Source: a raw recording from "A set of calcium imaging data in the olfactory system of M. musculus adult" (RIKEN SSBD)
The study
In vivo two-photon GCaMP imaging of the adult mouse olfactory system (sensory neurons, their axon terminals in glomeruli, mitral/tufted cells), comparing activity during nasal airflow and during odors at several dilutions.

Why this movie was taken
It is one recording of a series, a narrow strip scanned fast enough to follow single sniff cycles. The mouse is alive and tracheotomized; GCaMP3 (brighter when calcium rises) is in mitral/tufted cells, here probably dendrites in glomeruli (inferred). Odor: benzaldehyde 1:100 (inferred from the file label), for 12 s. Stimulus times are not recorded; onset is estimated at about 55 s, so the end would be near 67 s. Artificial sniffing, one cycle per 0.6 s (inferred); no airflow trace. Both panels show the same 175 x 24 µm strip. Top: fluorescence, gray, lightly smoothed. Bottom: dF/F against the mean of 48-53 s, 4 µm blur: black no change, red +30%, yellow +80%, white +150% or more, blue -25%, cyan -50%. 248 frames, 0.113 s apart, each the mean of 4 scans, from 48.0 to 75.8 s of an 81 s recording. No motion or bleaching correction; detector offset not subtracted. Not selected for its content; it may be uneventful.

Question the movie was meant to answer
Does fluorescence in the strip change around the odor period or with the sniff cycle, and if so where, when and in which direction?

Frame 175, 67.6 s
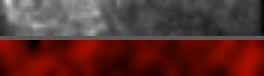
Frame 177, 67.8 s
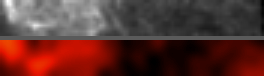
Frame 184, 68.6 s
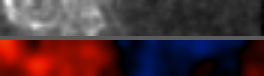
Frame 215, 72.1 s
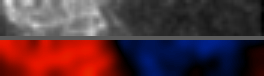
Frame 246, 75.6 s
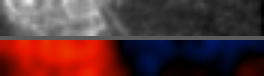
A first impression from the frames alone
Post-odor excitation starts in different dendrites from those brightest before odor, and its map drifts back before its level does. Seen: before odor the brightest structure is a compact spot at the upper edge, a short way inside the rim. At 67.6-69.4 s, as the glomerulus rises, the outer rim and a lower streak become brightest. The upper spot is dark relative to them and leaves a small hole in the dF/F map, still visible at 71.0-73.3 s. By 72.5-74.9 s the upper spots are bright again and the lower streak has faded, although the glomerulus is still 20-38% above baseline. The notes treat the gain as general and largest in the brightest dendrites, which does not describe this change. Inference: different mitral/tufted (or other GCaMP-positive) dendrites in one glomerulus may follow different post-odor time courses, with one group excited early and another held down longer. Cells sharing a glomerulus share receptor input, so a difference would point to cell-type or local-circuit effects. A slow, reversible shift in depth is the main rival.

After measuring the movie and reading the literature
One glomerulus: two regions peak at different times
In 4 of 4 trials from one field of one mouse, after the odor stops, a branch-like streak and the rim of a single smell-processing unit peak about 4 to 6 seconds before its slowest parts, so the map of brightness inside the unit changes; whether these are different cells is untested.

Two tests this claim needs cannot be run. There is no z-stack to show what a depth shift looks like, and no sparse labelling to say which cells are seen.

What is seen: benzaldehyde dims the left glomerulus, and at odor end it climbs to about 1.5 times its pre-odor level. In 4 of 4 trials of this one glomerulus, it does not do so as one unit. A branch-like streak and the rim peak near 69-70 s and then fall; other regions peak later. With pixels chosen in the other three trials, the fast set peaks at 69.3-69.7 s and ends at 0.73-0.87 of its peak, while the slow set peaks at 73.1-75.6 s and ends at 0.97-1.00. In trials 23 and 24, at equal interior brightness, the streak is 1.44 and 1.43 times brighter early than late, so these are not scaled copies.

What was narrowed: excitation hardly starts in different places. With light smoothing the streak leads the interior by 0 to 0.11 s in three trials, and clearly only in trial 24. Peak and decay carry the difference. The upper spot's loss begins at odor onset, is partly a shift of about 1 px at the cropped edge, and has not fully reversed in trials 21-23.

Could the imaging make it? Frame averaging (0.113 s) and display blur are far shorter than a difference of 4-6 s. The strip cuts the upper spots and stops at 75.8 of 81 s, so slow peaks may be later. A single plane mixes depths. Shifts of up to 3 px cannot produce the streak, and its residual shape repeats (r 0.76-0.93). The neighbour keeps its pattern in the same frames (noise-corrected r 0.97-0.99 against 0.81-0.91 on the left). Against this, the neighbour is dim and moves 0.2-0.6 px, a pixel-count comparison separates the two poorly, and trial 24 moves more than 1 px. Depth shift is unlikely, not excluded.

Sniff modulation is similar in depth and phase across most regions. From that I infer shared airflow drive with different slow recovery. Sister cells, compartments of one cell, an overlapping outside process and inhibition are all untested.

The nearest paper opened, PMC6597857, shows different inhalation-linked timing among sister tufted cells. What is left as new is a seconds-long change of the map within a glomerulus after a long odor. The likely source paper could not be read. I rate it a repeatable new case of a known kind.

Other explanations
1. Slow, reversible depth shift, about 10%. For: about 1 px lateral movement from odor onset, small vertical movement in the control, more in trial 24. Against: left-edge position changes only 0.1-0.5 px between early and late post-odor; the neighbour keeps its pattern. Needs a z-stack, which does not exist here.

2. An overlapping process that does not belong to this glomerulus (passing dendrite, juxtaglomerular cell), about 10%. Would keep the timing but remove the shared-input argument. Not separable here.

3. Lateral motion at the cropped edge as the whole cause, about 3%. Contributes to the upper-spot deficit; fails for the streak.

4. Pure gain, background or clipping, about 1%. Fails at matched level in trials 23 and 24, where the streak falls at constant interior; clipping is small in the streak.

5. Compartments of one cell rather than several cells: contained in the best explanation, untested.

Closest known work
All opened papers were read as passages around search words, not in full.

Nearest: PMC6597857 (opened). Sister tufted and periglomerular cells of one glomerulus differ in inhalation-linked onset, peak and duration. Same: temporal diversity within one glomerulus in vivo under artificial inhalation. Differs: somata and single inhalations, not slow recovery after a long odor inside the neuropil. Left as new: the seconds-long post-odor change of the map inside a glomerulus.

PMC5890244 (opened): diverse excitation and inhibition in sister M72 cells. Differs: spikes, awake, first sniff.

PMC3578271 (opened): odor-offset and inhibited responses in juxtaglomerular somata. Differs: dyes, cell bodies.

PMC4219419 (opened): nearby glomerular interneurons have different temporal patterns to one odor. Differs: cell bodies.

PMC8059884 (opened): suppressed M/T calcium is nearly always accompanied by suppressed glutamate input, which does not favour lateral inhibition as the cause. Differs: signals per glomerulus.

PMC6175855 (opened): neuropil onset and offset times uniform, interneuron times diverse. Differs: mainly axonal signal, light stimulus.

PMC10448113 (opened): in Xenopus, cells of one glomerulus are highly correlated, which speaks against.

PMC13116878 (opened): basal activity differs between glomeruli. Used for the reference to Iwata.

PMC3208311: tried, not in the open collection.

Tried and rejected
- Lateral motion: fitted, and brute-forced to 3 px; fails for the streak.
- One curve with different gain or background: fails at matched level.
- Circular choice of regions: held-out selection keeps the result.
- Averaging: onset leads shrink with less smoothing, so the onset claim was narrowed.
- Duplicate frames: none; saturation 0.03-0.04% overall, 0.09-0.24% in the glomerulus early after odor.
- A separate sniff phase for the streak: none consistent; the right part differs by up to about 26 degrees, not pursued.
- Pixel-count control: did not discriminate well.
- Pre-odor to odor map change: variable between trials (r 0.37-0.87) and mixed with a shift and possible light from the bright neighbour; not relied on.

